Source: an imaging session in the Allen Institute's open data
# Strong gratings quiet most inhibitory cells in a patch of visual cortex, while a small ensemble grows more active

One might expect the inhibitory neurons of visual cortex to work hardest when the visual input is strongest. In this mouse most did the reverse. Of 457 inhibitory cells in primary visual cortex, 72% were more active during a faint drifting grating than during a bold one. When bold gratings moved fast, four cells in five were less active than they were in front of an empty grey screen.

A minority ran against this trend, most strikingly eleven cells lying 225 to 252 µm below the surface. They grew more active with contrast and again with speed. They fluctuated together, largely independently of their neighbours, and at slower drift they favoured the axis of motion that most suppressed the majority. They may belong to a distinct cell type, and they are a candidate source of the suppression, although some of the evidence goes against that reading.

## The circuit and the experiment

Cortical inhibition comes from several families of cells. Parvalbumin cells mainly inhibit the cell bodies of excitatory neurons. Somatostatin cells inhibit dendrites and also other interneurons. VIP cells mainly inhibit somatostatin cells, and layer 1 holds further types, including the slow-acting neurogliaform cells. Because these families inhibit one another, a stimulus that excites one can silence another. Millman and colleagues (2020, eLife) found that VIP cells prefer low contrast and somatostatin cells high contrast.

Here a five-month-old female mouse carried the calcium indicator jGCaMP8s in inhibitory neurons of all families. Eight planes, each 400 µm across, were imaged about eleven times a second, from layer 1 at 29 µm down to 348 µm, near layer 4. The families were not labelled separately, so every cell-type name given to these cells below is a guess.

The mouse watched passively and ran on a disc about half the time. It saw 1,091 gratings drifting in eight directions, each lasting two seconds with one second of grey between. In two blocks the contrast varied from 5% to 80% at a slow drift of 1 Hz. In two others the contrast stayed at 80% and the drift varied from 1 to 15 Hz. Six minutes of grey divided the hour in half. The logged stimulus times ran 20 seconds early and were corrected. The contrast, speed and direction of each trial were inferred from the order of the stimulus codes and checked against the responses; the absolute directions are the least certain.

Activity is given as the percentage by which a cell's fluorescence differed from its own average during the long grey period. Differences between two such values are called points.

## 1. Contrast and speed both turn most inhibitory cells down

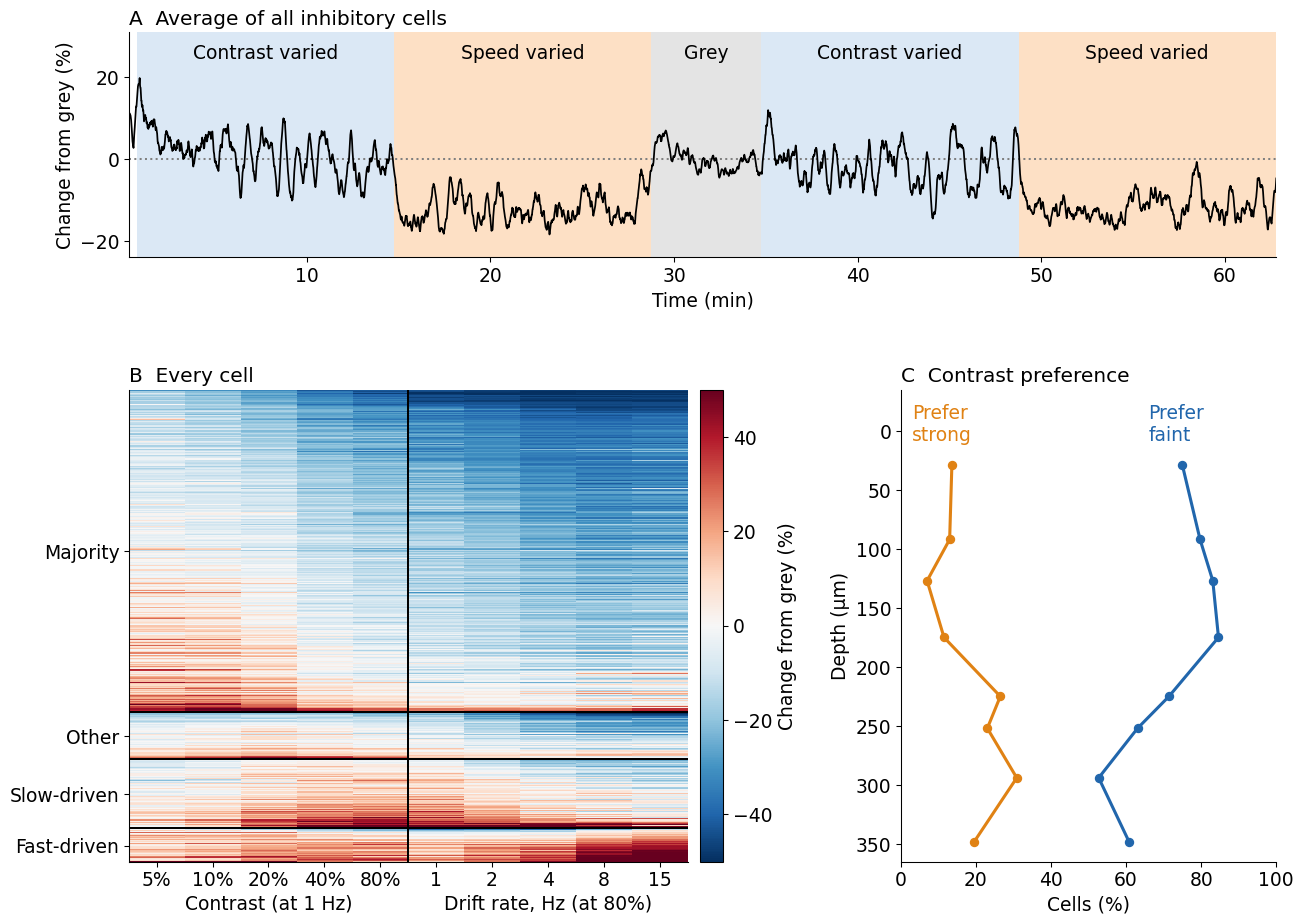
The average cell sat 2% above its grey level during 5% gratings, 6% below during slow 80% gratings, and 15% below during gratings at 8 to 15 Hz. Both speed blocks pulled the whole population down by 12%. Part of this was a lingering effect of earlier gratings, since occasional empty trials in those blocks averaged 6% below grey. Faint gratings were a real stimulus: they raised activity 7 points above the empty trials of their own blocks.

In all, 328 cells significantly preferred faint gratings (5 to 10%) to strong ones (40 to 80%), and 81 preferred strong. Cells preferring strong gratings made up 10% of those above 200 µm and 26% of those below.

Three groups are useful for what follows, though their borders are not sharp. Just 29 cells, the fast-driven group, were clearly driven harder by fast gratings than by slow ones. Setting those aside leaves 313 faint-preferring cells, called here the majority, and 69 strong-preferring cells, called slow-driven because 63 of them responded less as the drift sped up.

Running does not explain the pattern. Strong gratings gave less activity than faint ones in 84% of cells when the mouse stood still and in 75% when it ran. Nor is it produced by removing the glow of the surrounding tissue: without that correction 370 cells preferred faint gratings, though only 38 preferred strong. Changes in blood volume can dim fluorescence during gratings (Yogesh and colleagues, 2025, eLife) and may contribute. But the fall during fast gratings was half complete in 0.45 seconds, and cells in the same plane moved in opposite directions.

VIP cells are too small a family to account for seven cells in ten, so the suppression probably spans several families. Mouse visual cortex is known to operate as an inhibition-stabilised network, in which extra drive to inhibitory cells can lower their average firing (Sanzeni and colleagues, 2020, eLife). A plausible mechanism is that a few strongly driven interneurons quiet the excitatory cells, and the other interneurons then lose their main input. Excitatory cells were not recorded, so this is untested.

## 2. Excitation comes first, and suppression outlasts the stimulus

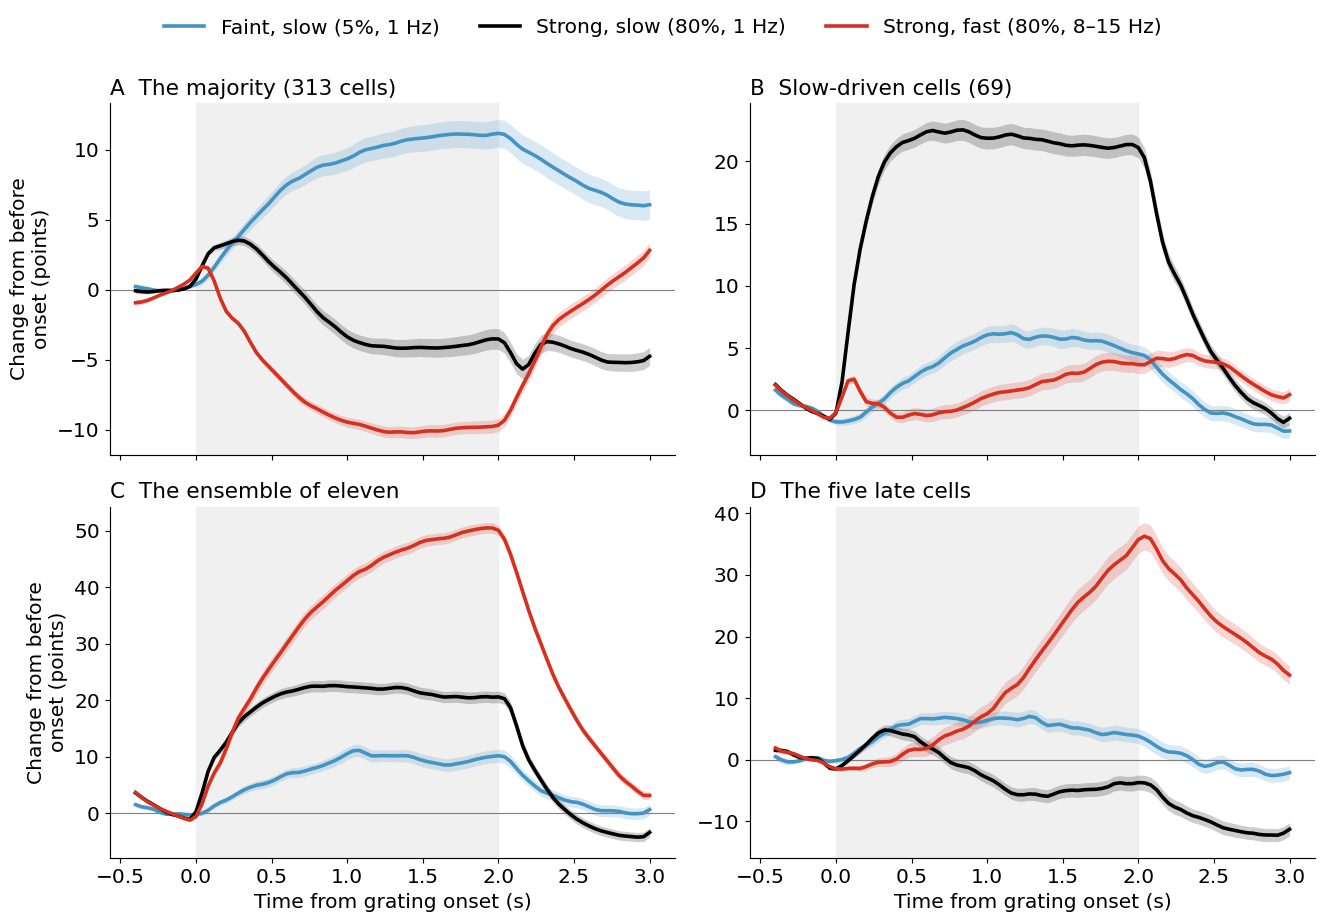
A strong, slow grating set off a sequence. The slow-driven cells reached half their response in 0.14 seconds and held it. The majority also began to rise, but peaked at 0.28 seconds after gaining less than 4 points, and fell below their starting level at about 0.7 seconds. In 115 of them both the early rise and the later fall were individually significant. A 5% grating produced no reversal, only a steady climb of about 11 points. About half of that climb also occurred on empty trials, probably as recovery from earlier gratings.

In its first 0.2 seconds the rise to a strong grating outran that recovery by about 2 points. The majority therefore do receive brief excitation, and something overtakes it, sooner when the drift is faster: the reversal came at 0.44 seconds at 2 Hz and 0.18 seconds at 4 Hz. Bugeon and colleagues (2022, Nature) found most inhibitory families predominantly excited by half-second gratings at 2 Hz. So brief a stimulus would catch mainly the early phase, though their gratings were also finer and confined to patches.

When the grating vanished, the difference between strong and faint trials halved in 0.4 seconds in the slow-driven cells. It took 1.7 seconds in the deeper members of the majority and 2.3 seconds in those above 200 µm (last figure, panel A). In these upper cells 84% of the difference remained when the next grating arrived. Slow inhibition could leave such a trace, but so could slow clearance of calcium, and these cells also had slower signals on grey.

The slow-driven cells behave as somatostatin cells are expected to, and their timing suits them to cause the reversal. They cannot be the whole explanation. Their activity fell from 19% above grey at 1 Hz to 1% below at 15 Hz, so they dropped out just where the majority were most suppressed.

## 3. Eleven cells form the core of a separate ensemble

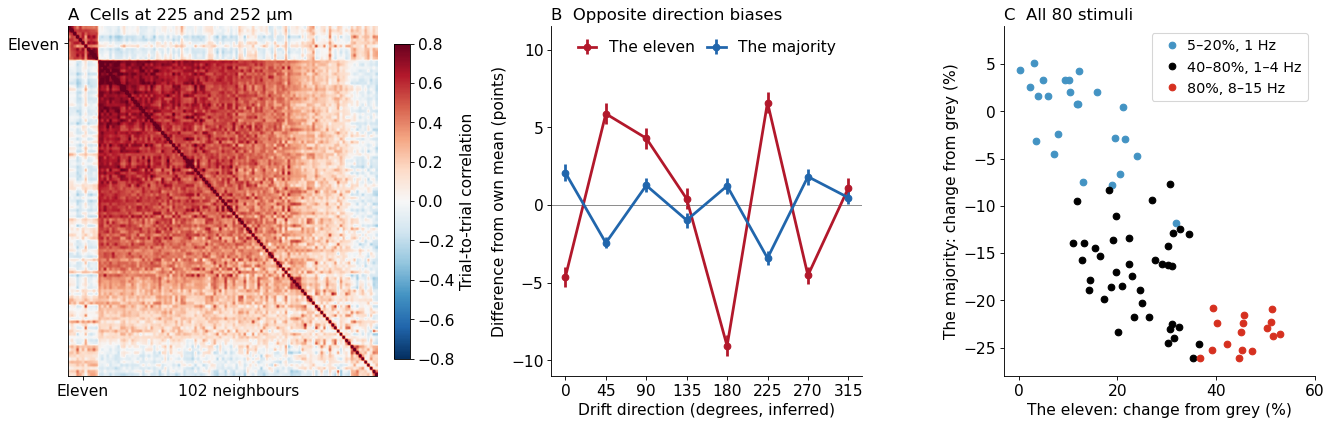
Among the 29 fast-driven cells, eleven stood out by rising and falling together. Their activity grew from 7% above grey at the lowest contrast to 27% at the highest. In the speed blocks it grew from 17% at 1 Hz to 48% at 15 Hz, the fastest drift tested. They answered a slow grating with a quick step, half complete in 0.17 seconds, but kept climbing for the whole two seconds of a fast one.

The response belongs to the cells themselves. Even without background correction they brightened by 23% at 15 Hz, while the tissue around them dimmed by 11%. They also responded when the mouse stood still.

With the effects of stimulus and running set aside, their trial-to-trial fluctuations had an average correlation of 0.55 with one another and 0.01 with the other 102 cells in the same two planes. Those neighbours correlated among themselves at 0.31. The eleven thus stood outside the shared fluctuation that moved most of the inhibitory population. The grouping persisted on the grey screen, with correlations of 0.35 within it and 0.07 to neighbours, a coherence that random sets of cells from those planes almost never matched. Ten of the eleven grouped together in each half of the session taken separately.

They were separate cell bodies, typically 157 µm apart and up to 323 µm. All lay in two adjacent planes, but the ensemble reached deeper. Three cells at 294 and 348 µm were just as tightly coupled to them, with a correlation of 0.53, and averaged 34% above grey at 15 Hz, although they gained little from speed. No member lay above 200 µm.

Interneurons of one type often share inputs and are electrically coupled, and either could bind such a group. One guess is a subtype of somatostatin cell. The excitatory synapses onto that family strengthen during repeated firing, which would suit a response that builds for two seconds.

## 4. The eleven mirror the majority, and at slower drift even in direction

The majority had a shared bias. At drift rates up to 4 Hz they were 3.2 points less active for oblique motion than for horizontal or vertical motion, and 87% of them leaned that way. One diagonal axis suppressed them most, even at 5 to 10% contrast. The strong single preference for front-to-back motion that Millman and colleagues described in VIP cells did not dominate this mixed population.

The eleven had the opposite bias, strongest along that same diagonal. They were 7.0 points more active for oblique motion, and all eleven leaned that way in both halves of the session. Both biases exceeded all of 5,000 shuffles, and both survived without background correction, at about 3 points each. The slow-driven cells, like the majority, were less active for oblique motion, but mainly along the other diagonal.

Across all 80 stimuli, the activity of the eleven and that of the majority correlated at −0.77. Some of this is built in, because the groups were defined by contrast and speed. Direction played no part in defining them, however, and direction differences alone gave a correlation of −0.52, or about −0.38 when the two groups were measured in different halves of the session.

The simplest reading is that the eleven, and unseen cells like them, inhibit the majority or the excitatory cells that feed it. Three results count against a simple version of this. On repeats of the same stimulus, a larger response in the eleven barely predicted a smaller one in the majority, with correlations between −0.01 and −0.19. During 4 Hz gratings the majority partly recovered in the final second while the eleven were still rising. And the mirror failed at the fastest drifts. From 4 to 15 Hz the eleven gained 20 points while the majority stayed about 23% below grey, and at 8 to 15 Hz both oblique biases vanished. The two groups may instead receive opposite versions of a common input. The oblique bias itself could arise in the retina, the thalamus or even the display.

## 5. Five upper cells respond more than a second late

A second group of fast-driven cells lay higher, at 127 and 175 µm. These five were about 11 µm across, an ordinary size at those depths. They responded modestly to faint gratings and stayed within about 5% of their grey level during strong gratings at 1 to 4 Hz. At 15 Hz they averaged 30% above grey, in both halves of the session, though single cells ranged from 5 to 55%.

Their timing was the surprise. They hardly changed for the first half second of a fast grating, reached half their peak only at 1.4 seconds, and were still climbing when it ended (second figure, panel D). The eleven reached the same mark at 0.5 seconds. Running tripled the response, but the delay was similar when the mouse stood, so it does not come from a late burst of running. The five fluctuated together, with a correlation of 0.54 against 0.12 with their neighbours, and were nearly independent of the eleven. About ten other cells, mostly deeper, also rose late, usually more weakly.

The five may be released gradually as an inhibitory input tires, or may accumulate a slow excitation. Their type is unknown, and with so few cells this is a lead to follow in other animals.

## 6. The stimulus shapes which cells running boosts

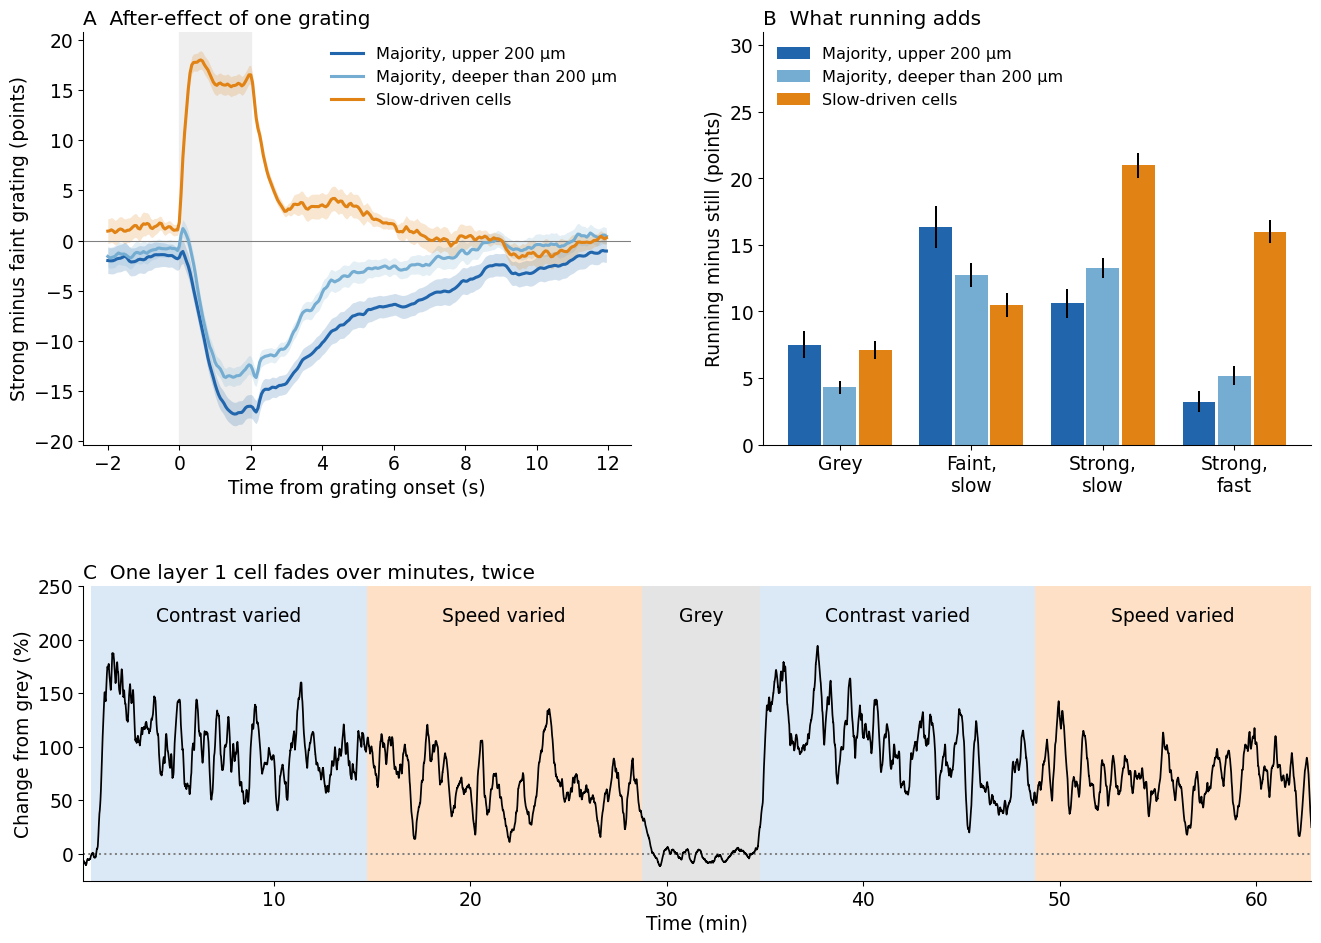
Compared with nearby moments of stillness, running raised the average cell by 7 points on grey and by about 15 points during slow gratings. It raised 74% of cells on grey and about 95% during slow gratings. That agrees with Pakan and colleagues (2016, eLife), who found that running activates VIP, somatostatin and parvalbumin cells alike during visual stimulation.

Which cells gained most depended on the screen. The upper members of the majority gained 16 points from running during faint gratings, 11 during strong slow ones and only 3 during fast ones. For the slow-driven cells the gains were 10, 21 and 16 points. For the eleven they were 6, 9 and 24. These three groups gained most under the stimulus they already preferred, as expected if running multiplies visual drive. The deeper members of the majority broke that rule, gaining 13 points during faint and strong slow gratings alike. Running and arousal cannot be separated here.

The mouse also kept time with the display, speeding up on average from 15 to 22 cm/s during each grating and slowing in the gaps. Its speed was much the same, 19 to 21 cm/s, at every contrast and drift rate. This rhythm may add to the rise seen at grating onset, but it cannot create the differences between stimuli.

## 7. Preferences hold for the hour, while a few layer 1 cells fade

All 234 cells that significantly preferred faint gratings in the first half still leaned that way in the second, as did 77 of the 94 that preferred strong ones. Of 366 cells sensitive to direction in the first half, 71% kept the same best axis of motion, against 31% by chance. Among the 61 most strongly tuned, 90% did.

The population's pattern in one half identified the direction of a strong grating in the other half on 91% of trials, where guessing gives 12.5%. Even at 5% contrast it succeeded on 47%, as did the glow of the surrounding tissue. These inhibitory cells carry a stable record of direction, perhaps inherited from tuned excitatory neighbours, even while most of them are suppressed.

A few cells did change slowly. Nine lost more than 15 points over the course of each 14-minute contrast block, and seven of those were among the 42 cells of layer 1. The most extreme was quiet on grey and rose to about 120% above that level in the first three minutes of gratings. It had faded to 90% by the end of that contrast block. After the grey interval it returned to 127%, then faded to 64% over the second contrast block. Bleaching would not reset in this way, and the focus drifted by no more than 1.5 µm.

Layer 1 receives feedback from higher cortical areas and input from arousal systems. These cells may follow a signal that wanes as stimulation becomes familiar, or they may simply adapt over minutes.

## What this session adds

In this one patch of one mouse, the activity of most inhibitory cell bodies fell as the stimulus grew stronger, and different small minorities took over for slow and for fast motion. That need not mean that excitatory cells received less inhibition, because a few interneurons can have powerful outputs and calcium reports fast firing imperfectly. A single passive session also says nothing about learning. It does make a testable prediction: the eleven and their deeper partners should share a molecular identity, and if they cause the suppression, silencing cells of that type should relieve it most for fast gratings and remove the bias against oblique motion.

